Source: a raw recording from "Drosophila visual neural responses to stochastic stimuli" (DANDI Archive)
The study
The authors image neurons of the motion-detection circuit in the optic lobe of living fruit flies by two-photon microscopy while the flies view visual stimuli. They alter ion channel expression in single cell types to ask how input timing relates to the speed tuning of motion detection. Mi1 is an excitatory medulla input to the direction-selective T4 cells.

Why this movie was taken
It is one of many recordings made to compare the responses of manipulated and control neurons. This female fly carries a dominant-negative eag potassium channel in Mi1 (Mi1_GC6f_eagDN). Mi1 neurons express GCaMP6f, which brightens as calcium rises (excitation 930 nm). One grayscale fluorescence panel; scale not recorded. The clip is an excerpt (raw frames 7901-8680 of 10105), 4 frames averaged into each, 195 frames from 0 to 59.69 s, about 0.31 s apart. Times assume the stated 13 Hz; the series header says 3 Hz, taken to be an error. What was shown to the fly during the clip, and when, is not stored. Stripes or uniform flicker are probably stray stimulus light. Frames appear already motion-corrected, which can leave black margins and jumps. Smoothing is 1 px, contrast is fixed for this movie only, and bleaching is uncorrected. The picture may be rotated or mirrored.

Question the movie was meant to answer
How does calcium in Mi1 neurons carrying this channel manipulation vary over time during a visual stimulus session?

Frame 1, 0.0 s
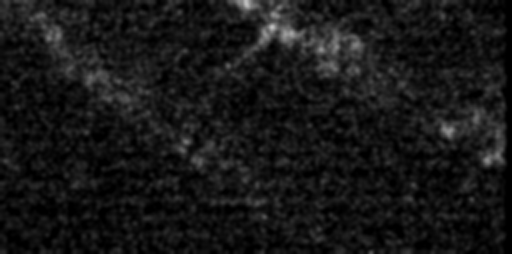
Mi1 neurons repeat once per visual column in the medulla, each sending a fibre inward through the layers, with dendritic arbors mainly in M1 and M5 (PMC7655108) and output arbors in M9-10 (PMC6845231). From other work, the lamina neuron L1 depolarizes when light falls and releases glutamate. The glutamate-gated chloride channel GluClα, together with the GABA receptor Rdl, turns this into inhibition of the ON pathway; because Mi1 keeps responding when it alone loses GluClα, the inversion is spread over several synapses (PMC6845231). Brightening lifts the inhibition, so Mi1 depolarizes, calcium enters, and its cholinergic terminals excite T4 dendrites in M10. T4 compares Mi1 with inputs of different timing and position, so Mi1 kinetics should influence which speeds T4 prefers. Eag is a voltage-gated potassium channel that helps repolarize the membrane. The dominant-negative subunit should weaken that current and might enlarge or prolong responses, though a calcium signal alone, without a control fly, cannot prove it.

At this moment GCaMP6f reports weak, uneven signal. A faint oblique band and a brighter clustered strip are probably arbors of neighbouring Mi1 cells lying in medulla layers, and the thin process leaving the brighter strip is probably a neurite. Separate brighter patches lie farther along the tissue, but which layer each belongs to cannot be settled here. The brighter arbors may hold more calcium, express more indicator or simply contain more membrane in the focal plane; one frame cannot distinguish rest from response.

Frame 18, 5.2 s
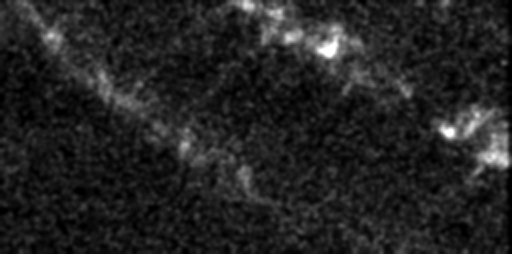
Mi1 arbors probably undergo a shared calcium rise late in this interval. GCaMP6f stays weak and fluctuates for about four seconds, including a brief, modest brightening of the far patches near 1.8 s. Fine stripes from stray stimulus light cross the tissue through most of that time and vanish at 4.6 s. The far patches brighten by 4.9 s, and by 5.2 s the clustered strip and the faint band have joined them, each at about twice its earlier signal. Stray light itself would lift the whole field evenly, but this gain is concentrated in the arbors. The display therefore probably changed just before Mi1 responded. Its stray light did not become clearly brighter on average, so a switch from a steady to a changing stimulus is as likely as a simple light increase. Either could relieve L1's inhibition of many Mi1 cells together, letting calcium enter arbors in several layers at once.

Movement in depth may add to the gain: the neurite leaving the clustered strip has nearly faded, while fine processes near the far patches and at the end of the faint band have become clearer. Without the decay or a control fly, this rise says nothing yet about the Eag manipulation.

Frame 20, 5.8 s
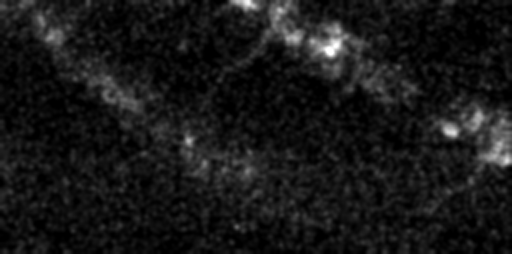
Mi1 arbors probably hold some of their raised calcium, but the clearest change is which parts of the cells lie in focus. Within about 0.3 s the neurite leaving the clustered strip returns, and a similar process lengthens from the far patches, while the fine process at the end of the faint band disappears and an oblique one among the far patches breaks into spots. Calcium entry would not swap processes this way; a small shift in depth, probably brain movement, would.

The two neurites run nearly parallel across the gap toward the faint band, as expected if they are the columnar fibres of separate Mi1 cells linking layers. The far patches therefore probably continue the same layer as the clustered strip.

The strip stays bright while the faint band and the brightest far patch dim modestly. With focus changing, that unequal loss cannot be read as calcium clearance or as a sign of weakened Eag current.

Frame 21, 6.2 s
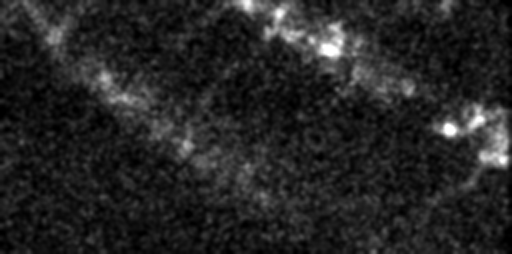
Mi1 arbors probably gain calcium again in every visible layer. Within 0.3 s the compact, bouton-like swelling in the far patches and the arbor beside it brighten by about 40%, the faint band by nearly as much and the clustered strip by about 25%, so the modest dimming at 5.8 s was not the start of a steady decay. Background stray light also rises, but the gains remain after allowing for it. A further pulse of calcium entry shared across columns is possible, because GCaMP6f can rise this fast and a brightening stimulus would relieve L1's inhibition in all of them.

Focus may explain some of the local detail. The swelling and arbor sharpen, and a thin bridge now seems to join them, perhaps a branch connecting varicosities of one Mi1 cell. The far patches' neurite thickens near its base while the clustered strip's neurite becomes hard to follow, as small brain movement would produce. The gain does not look column-specific, and nothing yet isolates the effect of weakened Eag current.

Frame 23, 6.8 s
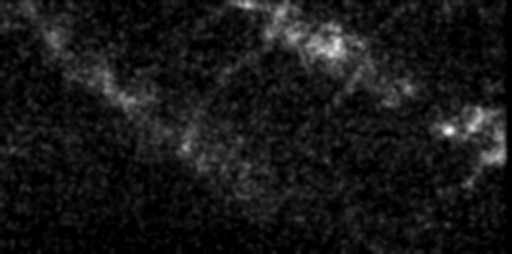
Calcium in the Mi1 arbors probably falls for a moment in all the visible layers, as expected if the drive lifting L1's inhibition weakens and pumps clear calcium. The bouton-like swelling and neighbouring far arbors dim by 6.5 s, the swelling further by 6.8 s, when it has lost about a third of its signal. The faint band loses 20 to 30%, and the clustered strip, which holds at 6.5 s, loses less. The swelling remains compact as it dims, which fits calcium loss. Much of the tissue between and beside the layers darkens too, so the stimulus light was probably falling; subtracting that stray light shrinks the drop but does not abolish it.

Depth still shifts. The strip's neurite returns and by 6.8 s can be followed across most of the gap to the faint band, while a second, short process appears beside it and the far patches' neurite shortens. This strengthens the reading that columnar Mi1 fibres join these layers. The bridge to the swelling fades, so that proposed connection remains uncertain. Such a brief, focus-affected decline cannot show whether weakened Eag current slows recovery.

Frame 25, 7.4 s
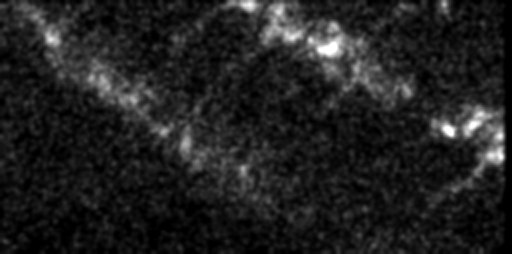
Calcium in the Mi1 arbors probably rises again across more than one layer, as another lift of L1's inhibition would produce. By 7.1 s the bouton-like swelling and the arbor beside it brighten by 40 to 50%, while the clustered strip and faint band gain little beyond stray light. By 7.4 s the strip, its brightest spot and the faint band have risen too, the band with small bright points along it. The dark tissue between layers gains much less, so stray light alone is a poor explanation. The decline at 6.8 s now looks like a brief dip rather than the start of sustained calcium clearance.

Focus still contributes. The far patches' neurite shortens or fades at 7.1 s, then extends well into the gap by 7.4 s, while the strip's main neurite weakens and another process appears from the strip's opposite end. These roughly parallel fibres strengthen the columnar reading. The later gain in the strip and band could be partly refocusing, so it does not establish a calcium delay between columns or layers, or an effect of weakened Eag current.

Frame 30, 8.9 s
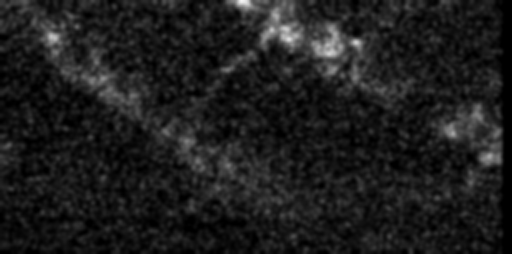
Calcium in the Mi1 arbors probably stays high for about 1.2 s and then falls in several layers together, as expected when L1's inhibition returns and pumps clear calcium. The bouton-like swelling remains bright through 8.6 s, although the arbor beside it has already begun to dim. By 8.9 s both have lost much of their signal, and the clustered strip's bright spots and the faint band are weaker too.

The strip's neurite remains visible as its arbors dim, so a complete loss of focus is unlikely there. In the far patches, the swelling also blurs and its neurite nearly vanishes, so movement in depth probably exaggerates that drop. The step is therefore not a clean measure of GCaMP6f decay or of weakened Eag current.

At 8.3 and 8.6 s the strip's neurite crosses the gap to an elongated spot in the faint band, the best evidence so far that a columnar Mi1 fibre links these layers.

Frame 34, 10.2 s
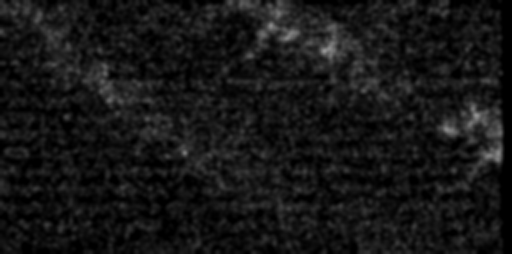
Calcium in the Mi1 arbors probably rebounds briefly, then falls in all the visible layers. At 9.2 s the clustered strip's spots, the bouton-like swelling and the faint band brighten, so the loss at 8.9 s was another short dip, not the start of lasting clearance. Signal is largely held at 9.5 s, just as the fine stray-light stripes seen early in the clip return, then drops steeply by 9.8 s. The strip and faint band dim further by 10.2 s, while the far patches lose no more.

Focus loss cannot easily explain the first step, because the strip's neurite is thin and sharp at 9.8 s as the arbors beside it dim. By 10.2 s that neurite has broken up, so movement may add to the later loss.

The returning stripes suggest that the display goes back to its earlier state, and the tissue between layers settles near its early level rather than going dark. A steady, lit display would no longer give Mi1 repeated brightenings, so L1-driven inhibition could hold calcium down without darkness. This is the clearest decline so far, though it gives no measure of Eag's effect without a control.

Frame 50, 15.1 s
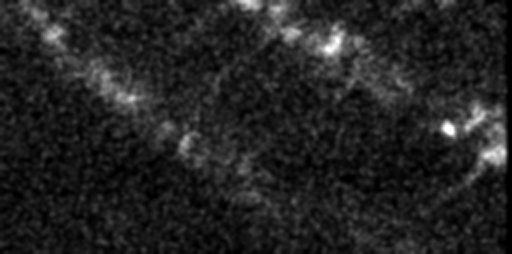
Calcium in the Mi1 arbors probably stays near its low level for more than four seconds, then surges in all the visible layers. The far patches lose a little more signal by 11.1 s, then the arbors only flicker weakly through 14.2 s, so most clearance was over within about 1.5 s. At 12.6 s the strip's neurite is sharp while its arbors remain dim, so focus loss alone cannot explain the quiet period.

Stray-light stripes persist through the quiet period and vanish at 14.8 s, when the swelling and the strip's brightest spot begin to rise. By 15.1 s the bouton-like swelling, clustered strip and faint band all brighten strongly, far more than the tissue between them. The far patches' neurite also reappears, so refocusing may add to the gain.

Stripes vanish before both rises, near 5 and 15 s, and return with the fall near 10 s, so Mi1 probably follows a stimulus that alternates every 5 s. The quiet state is probably not darkness: its stray light is steady, and light during the bright state sometimes falls below it. A fluctuating stimulus, whose brightenings repeatedly lift L1's inhibition, would fit the bright state. Mi1 evidently still returns to low calcium with Eag weakened; whether more slowly than normal needs a control.

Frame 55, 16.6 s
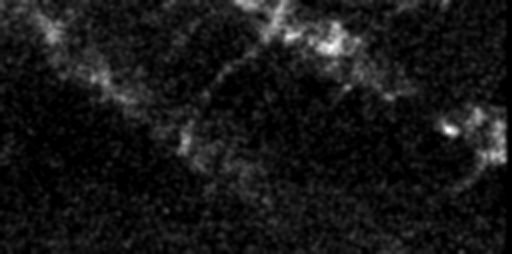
Mi1 arbors probably hold raised calcium for about 1.5 s after the surge, with only a small loss at its end. The bouton-like swelling, clustered strip and faint band stay well above their earlier quiet level through 16.3 s, which suggests continued or repeated visual drive rather than one brief pulse of calcium entry. The arbor beside the swelling dims first, by 16.3 s. At 16.6 s the swelling and the strip's brightest spot look weaker, but stray light across the tissue halves in the same step; allowing for it, they lose only about 10% and the upper faint band almost nothing. A momentary drop in stimulus light is plausible, and Mi1 calcium may have begun to follow it as L1-driven inhibition returned.

The strip's neurite, nearly lost at 15.4 s, is at its clearest at 16.6 s, just as the arbors dim. It reaches almost to the elongated spot in the faint band and, at its other end, seems to continue through the strip, as a columnar Mi1 fibre passing through a layer would. Refocusing and the darker background, not calcium, probably revealed it. One step of dimming is not sustained clearance.

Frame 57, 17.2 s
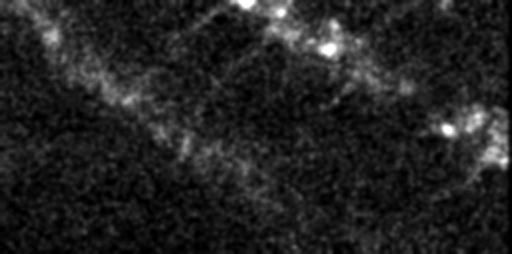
Calcium in the Mi1 far patches probably rises again, so the dimming at 16.6 s was not the start of lasting clearance. At 16.9 s the bouton-like swelling is still dimmer and broader, while the arbor beside it has already brightened. By 17.2 s the swelling brightens by about 30%, while the clustered strip and faint band gain only about 10% beyond stray light, although the strip's brightest spot looks more compact. The tissue between layers lightens at 16.9 s and stays lighter, probably from stray stimulus light. A light increase lifting L1's inhibition would fit the far patches' gain, but it should reach the strip as well, so the uneven response is not clearly a shared calcium rise.

Focus shifts again: the strip's main neurite fades, the elongated spot it pointed to weakens, and a process reappears from the strip's opposite end. The swelling's change from blurred to compact could therefore be partly refocusing, and its lag behind the neighbouring arbor cannot be read as slower calcium kinetics or an effect of weakened Eag current.

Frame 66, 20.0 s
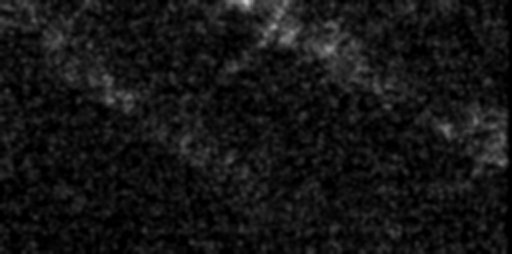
Calcium in the Mi1 arbors probably stays high until about 19 s, then falls in all the visible layers. The clustered strip, bouton-like swelling and faint band weaken slightly by 19.1 s, more by 19.7 s, and steeply by 20.0 s. The strip's fibre can still be followed through its dim arbors at 20.0 s, so complete focus loss is unlikely, although its shortened course across the gap suggests some movement.

The stray-light stripes return at 19.7 s, one step before the steep drop, just as they returned at 9.5 s before the fall near 10 s. Rises near 5 and 15 s and falls near 10 and 20 s, each beginning as the stripes change, strengthen the case that Mi1 follows a stimulus with a roughly 10 s cycle. The fall probably marks the end of fluctuating light, when brightenings no longer lift L1's inhibition, rather than the start of darkness. Recovery remains possible with weakened Eag; its normal speed is not shown here.

At 18.2 s the strip's neurite again reaches the elongated spot in the faint band, and a curved bridge joins the swelling to its neighbouring arbor, supporting the branch doubted at 6.8 s.

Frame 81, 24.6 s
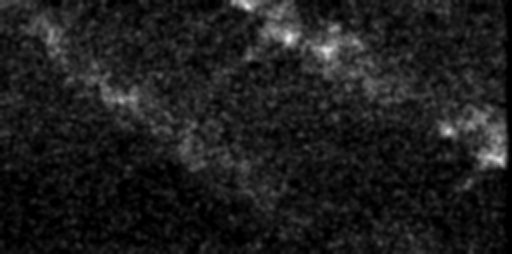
Calcium in the Mi1 arbors probably sinks to its lowest level so far, then surges again. At 20.9 s the strip's neurite is thin and sharp beside dim arbors, so low calcium rather than lost focus explains the early quiet. Stray-light stripes continue throughout it. The arbors are faintest at 23.1 s, when the bouton-like swelling and faint band barely stand out. The neurite is hard to find as well, so movement in depth probably deepens this late trough, which should not be read as slow calcium clearance.

At 23.4 to 24.3 s the swelling and nearby far arbors recover somewhat, no more than they had flickered during earlier quiet periods. The stripes vanish by 24.6 s, and in that step the strip, faint band and far arbors brighten together; all are well above the quiet level by 24.9 s. The far patches' small early gain therefore need not mean that their columns respond first, and a reappearing neurite there points to refocusing.

A third rise, after those near 5 and 15 s and again as the stripes vanish, supports the roughly 10 s cycle and a change from steady to fluctuating light. Mi1 with weakened Eag still responds repeatedly.

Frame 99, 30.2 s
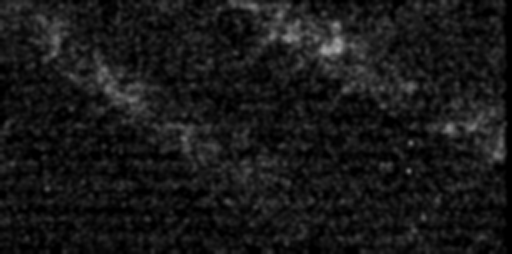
Calcium in the Mi1 arbors probably stays high for about five seconds, then falls by 30.2 s. The raised phase is uneven: the clustered strip and faint band sag at 25.5 s, and all the arbors brighten at 26.5 s, with the swelling at its most intense in this phase. Fluctuating light could produce this, since stray light between the layers also varies from step to step, but shifting focus contributes: the strip's neurite sharpens at 26.5 s and then fades.

The swelling is still bright at 29.2 s but barely stands out at 30.2 s. The strip also dims, while the upper faint band loses less. The far patches' neurite vanishes too, so movement probably exaggerates their drop, and the unequal loss need not mean layers clear calcium at different rates. Stray-light stripes return at 29.5 s, just before the drop, as they did before the falls near 10 and 20 s, and the light becomes steady again.

This third fall supports the roughly 10 s cycle: Mi1 probably loses its drive when fluctuating light gives way to steady light, and L1-driven inhibition is no longer repeatedly lifted. Mi1 with weakened Eag sustains its response without locking on, though a control is needed to judge its duration.

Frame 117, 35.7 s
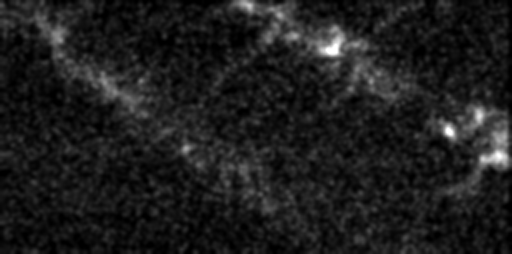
Calcium in the Mi1 arbors probably finishes falling, stays low for about three seconds, then rises again. The faint band, still visible at 30.2 s, has weakened by 31.1 s and almost faded by 32 s, so its smaller early loss did not mean that its layer holds calcium for long. The arbors remain weak through 34.5 s, apart from a brief brightening of the far patches near 32.9 s.

At 34.8 s, as the stray-light stripes vanish, the clustered strip and faint band roughly double while the tissue between them stays dark, which argues against stray light. The gain does not last: by 35.1 s both have lost much of it, as stray light also drops by about a third. Only from 35.7 s do the strip, band, bouton-like swelling and far arbors rise together and stay high. A brief brightening followed by dimming, which lifts and restores L1's inhibition, could produce this false start. The far patches join it weakly, but the neurites of the far patches and strip also come and go, so a real difference between columns cannot be claimed.

A fourth rise strengthens the roughly 10 s cycle. With Eag weakened, Mi1 still recovers and responds, with no obvious loss of strength.

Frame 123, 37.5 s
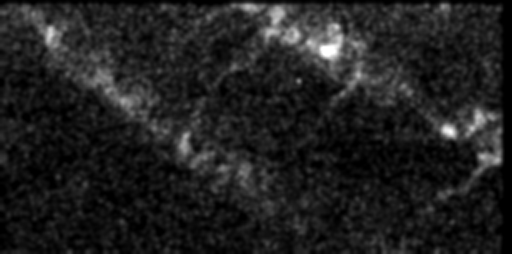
Mi1 arbors probably keep their raised calcium throughout this interval, as expected if continuing visual drive repeatedly lifts L1's inhibition across many columns. The clustered strip stays steady, well above its earlier quiet level. The bouton-like swelling dips by about a quarter at 36.6 s and has partly recovered 0.3 s later, while the strip and upper faint band change little beyond the fall in stray light. This dip is therefore local and brief, so focus or a short calcium dip in those columns is likelier than shared clearance.

By 37.5 s the clearest gain is anatomical. Two fibres leaving the strip and one leaving the far patches sharpen together and run nearly parallel toward the faint band; the first points to the elongated spot there, which also brightens. Repeated columnar Mi1 fibres would look like this. A thin process also links the swelling to the strip's near end, supporting a shared layer. Refocusing probably revealed these fibres, and the brighter spots need not mean extra calcium or an effect of weakened Eag.

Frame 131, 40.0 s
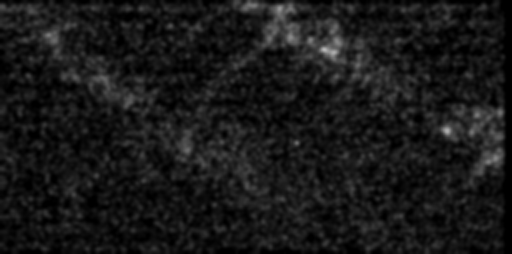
Calcium in the Mi1 arbors probably stays high for about two more seconds and then falls across the visible layers. The clustered strip remains strong through 39.1 s, although the faint band has begun to weaken. The strip and faint band are dimmer by 39.7 s, and by 40.0 s they and the bouton-like swelling have lost much of their signal.

The strip's main fibre sharpens at 39.4 to 39.7 s and can still be traced toward the elongated spot at 40.0 s, so complete focus loss is unlikely there. Its second fibre and the far patches' neurite fade, so movement may exaggerate losses elsewhere. Stray-light stripes return at 39.7 s, one step before the steepest drop, as they returned with each earlier fall. The tissue between layers does not go dark as they do, so Mi1 probably loses its drive when fluctuating light gives way to steady light, without repeated brightenings to lift L1's inhibition.

A fourth fall strengthens the roughly 10 s cycle, and Mi1 with weakened Eag again leaves its raised state. The process linking swelling and strip at 37.5 s soon vanished, so that connection remains uncertain.

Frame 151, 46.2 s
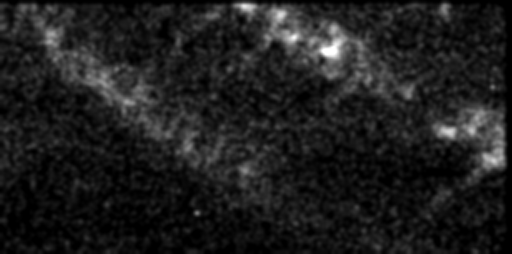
Calcium in the Mi1 arbors probably finishes clearing, stays low for about three seconds, then surges in all the visible layers. The clustered strip loses most of its remaining signal by 40.9 s and is weakest near 42.2 to 43.1 s, while stray-light stripes cross the tissue. A slight sharpening of the bouton-like swelling at 43.1 s is gone by 44.0 s, so it was probably focus.

The strip's brightest spot gains by 44.3 s, and the swelling and faint band by 44.6 s as the stripes fade; by 45.2 s all are bright while the tissue between them stays dark, so stray light cannot explain the rise. At 45.5 s every arbor loses about a third of its signal, then recovers by 46.2 s. With no neurite clearly revealed at the dip, a brief lapse of visual drive, letting L1's inhibition return, is as likely as a loss of focus. No layer or column clearly leads beyond one or two steps. By 46.2 s the swelling is broader without exceeding its 45.2 s level, and the far patches' neurite lengthens as the strip's main fibre fades, so depth still shifts.

This fifth rise fits the roughly 10 s cycle. Mi1 with weakened Eag still responds strongly, but only a control could show whether its responses are enlarged.

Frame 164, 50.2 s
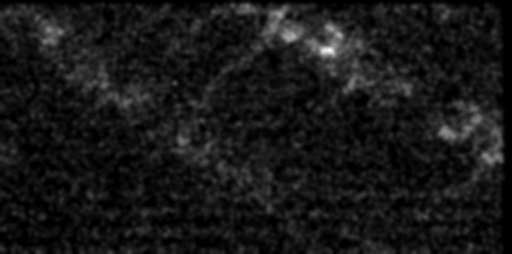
Calcium in the Mi1 arbors probably stays high for about three and a half more seconds and then falls across the visible layers. The bouton-like swelling, broad at 46.2 s, is compact and bright from 46.8 s. The swelling and faint band both sag between about 48.3 and 49.2 s and recover by 49.5 to 49.8 s, so neither layer fades ahead of the other. By 50.2 s the swelling, neighbouring far arbors and faint band have dimmed by about a third or more, the clustered strip by about a quarter.

The strip's main fibre is sharp at 50.2 s and reaches nearly to the elongated spot, so lost focus cannot easily explain the dimming there. Both this fibre and the far patches' neurite nearly vanish at 48.9 s and return by 49.5 s, so movement probably contributes to that sag. A curved bridge again joins the swelling to its neighbouring arbor, supporting a branch.

Stray-light stripes return at 49.5 s, about 0.6 s before the drop, as at each earlier fall. Steady light would then no longer lift L1's inhibition repeatedly. This fifth fall fits the roughly 10 s cycle; Mi1 with weakened Eag still leaves its raised state each time.

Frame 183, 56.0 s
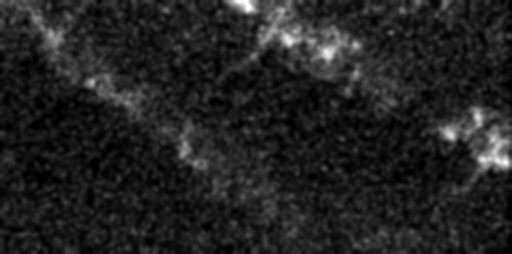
Calcium in the Mi1 arbors probably completes its fall almost at once, stays low for about four seconds, then surges across the visible layers. The clustered strip, swelling and faint band are already near their quiet level at 50.5 s, within about 0.7 s of the last bright step, so most clearance is fast. The later flickers are small: at 52.0 s the strip's fibre sharpens and the far arbors partly recover, probably by refocusing. By 54.2 s the bouton-like swelling and faint band barely stand out, although a short length of the strip's fibre remains visible, arguing against complete focus loss there.

The stray-light stripes fade by 54.5 s, the arbors begin to brighten at 54.8 s, and by 55.1 s the swelling, strip and faint band all gain far more than the tissue between them. At 56.0 s they stay high, and the faint band gains compact spots, including the elongated one, perhaps partly through refocusing.

Stripes span this low phase, as they did the earlier ones, so they mark a stimulus state, not only its onset. That state is probably steady light rather than darkness, with few brightenings to lift L1's inhibition. This sixth rise fits the roughly 10 s cycle; Mi1 with weakened Eag shows little sign of fatigue.

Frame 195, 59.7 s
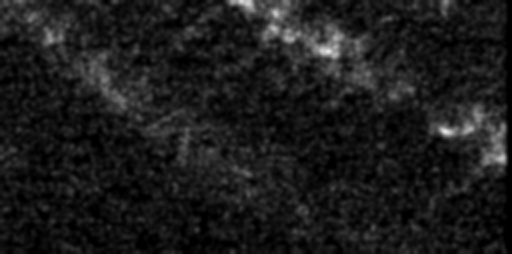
Mi1 arbors probably hold raised calcium for about three more seconds, and some may begin to lose it as the clip ends. The clustered strip stays bright through 59.4 s, and the bouton-like swelling is strongest near 57.5 to 57.8 s before weakening gradually. In the last step, to 59.7 s, the strip and faint band each lose about a quarter of their signal, while the swelling and the arbor beside it regain a little. The loss is therefore not shared, unlike the earlier falls.

Focus clearly changes in that step: the strip's main fibre and the far patches' neurite nearly vanish, fine oblique processes appear within the faint band, and the swelling stretches into a curved bridge to its neighbouring arbor. Stray-light stripes have not clearly returned. A sixth fall near 60 s, with steady light no longer lifting L1's inhibition, would fit the roughly 10 s cycle, but this step cannot confirm it.

At 58.5 s the strip's fibre runs almost continuously to the elongated spot, strengthening the columnar link. Across the clip, Mi1 with weakened Eag repeatedly enters and leaves a high-calcium state; whether its timing or size is altered needs controls and the stimulus record.

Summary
Mi1 neurons relay light increases to T4. From other work, L1 drives their inhibition when light falls, through GluClα and the GABA receptor Rdl at several synapses (PMC6845231); brightening lifts that inhibition, and calcium enters. Here, GCaMP6f shows Mi1 arbors alternating between low and high calcium across several columns and probably more than one layer. Signal rises near 5, 15, 24.6, 35, 45 and 55 s and falls near 10, 20, 30, 40 and 50 s. Each high phase lasts roughly five seconds. Stray light supplies a clue to the stimulus: fine stripes fill every low phase and disappear in every high phase, switching within about 0.6 s of each calcium change except the slower sustained rise at 35.7 s. Stray light in the low phases is steady, not dark. In the high phases its mean is only slightly higher, but it fluctuates about three times more and sometimes falls below the steady level. Mi1 is therefore probably driven by fluctuating light alternating with steady light, not by light alternating with darkness. Thin, nearly parallel fibres between the strip and faint band (37.5 s) are probably columnar Mi1 fibres. Brain movement changes which fibres are in focus, and stray light inflates many single-step changes. With Eag weakened, Mi1 still responds and recovers each cycle; the last four high phases are somewhat weaker on average than the first two, which adaptation, bleaching or focus could explain.

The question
The movie answers this partly. Mi1 calcium varies in a roughly 10 s cycle, with about half of each cycle high and arbor signal about 2.3 times the low level after subtracting stray light. The rises at 15.1 and 45.2 s and the falls at 9.8 and 20.0 s show it best. At both falls the strip's fibre remained visible as its arbors dimmed, and at 45.2 s the tissue between layers stayed dark, so focus and stray light are incomplete explanations. A second recording from this fly shows the same cycle locked to the stripes in the same way. In another fly with the same manipulation some columns prefer the opposite state. A third such fly and the one control clip examined show the same stray-light alternation but differ between its states by only a few percent. The cycle's size therefore varies between flies or recording sites and cannot be credited to Eag. Without stimulus times and matched controls, the movie cannot show how Eag alters amplitude or kinetics.

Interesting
1. Mi1 calcium forms plateaus. On average it reaches most of its high level within about 0.6 s and shows no early decay, whereas in other work Mi1 calcium peaks after a steady light step and decays to a plateau within 2 s (PMC6845231). Fluctuating light that keeps renewing the response is the likelier cause; slow repolarization with weak Eag is another. The plateaus are fairly certain, their cause is not. Compare single light steps with fluctuating light in control and eagDN flies, with voltage imaging.

2. Short dips interrupt the plateaus in several arbors together (6.8, 8.9, 45.5 s), and some accompany drops in stray light. Mi1 may be following rapid stimulus fluctuations, as the study's title might suggest; movement or imperfect removal of stray light could mimic this. Confidence is low to moderate. Correlate dips with the stimulus record, using a calcium-independent red reference to remove movement.

3. The compact swelling and strip spots gain more signal than the faint band in absolute terms, but every compartment changes by nearly the same factor (about 2.2 to 2.6) and none consistently fades first. Mi1 layers therefore probably share one calcium time course at this resolution, with brightness set by membrane or indicator content. Confidence is moderate. Image single labelled Mi1 cells faster and volumetrically, and localize calcium channels and Eag by layer.

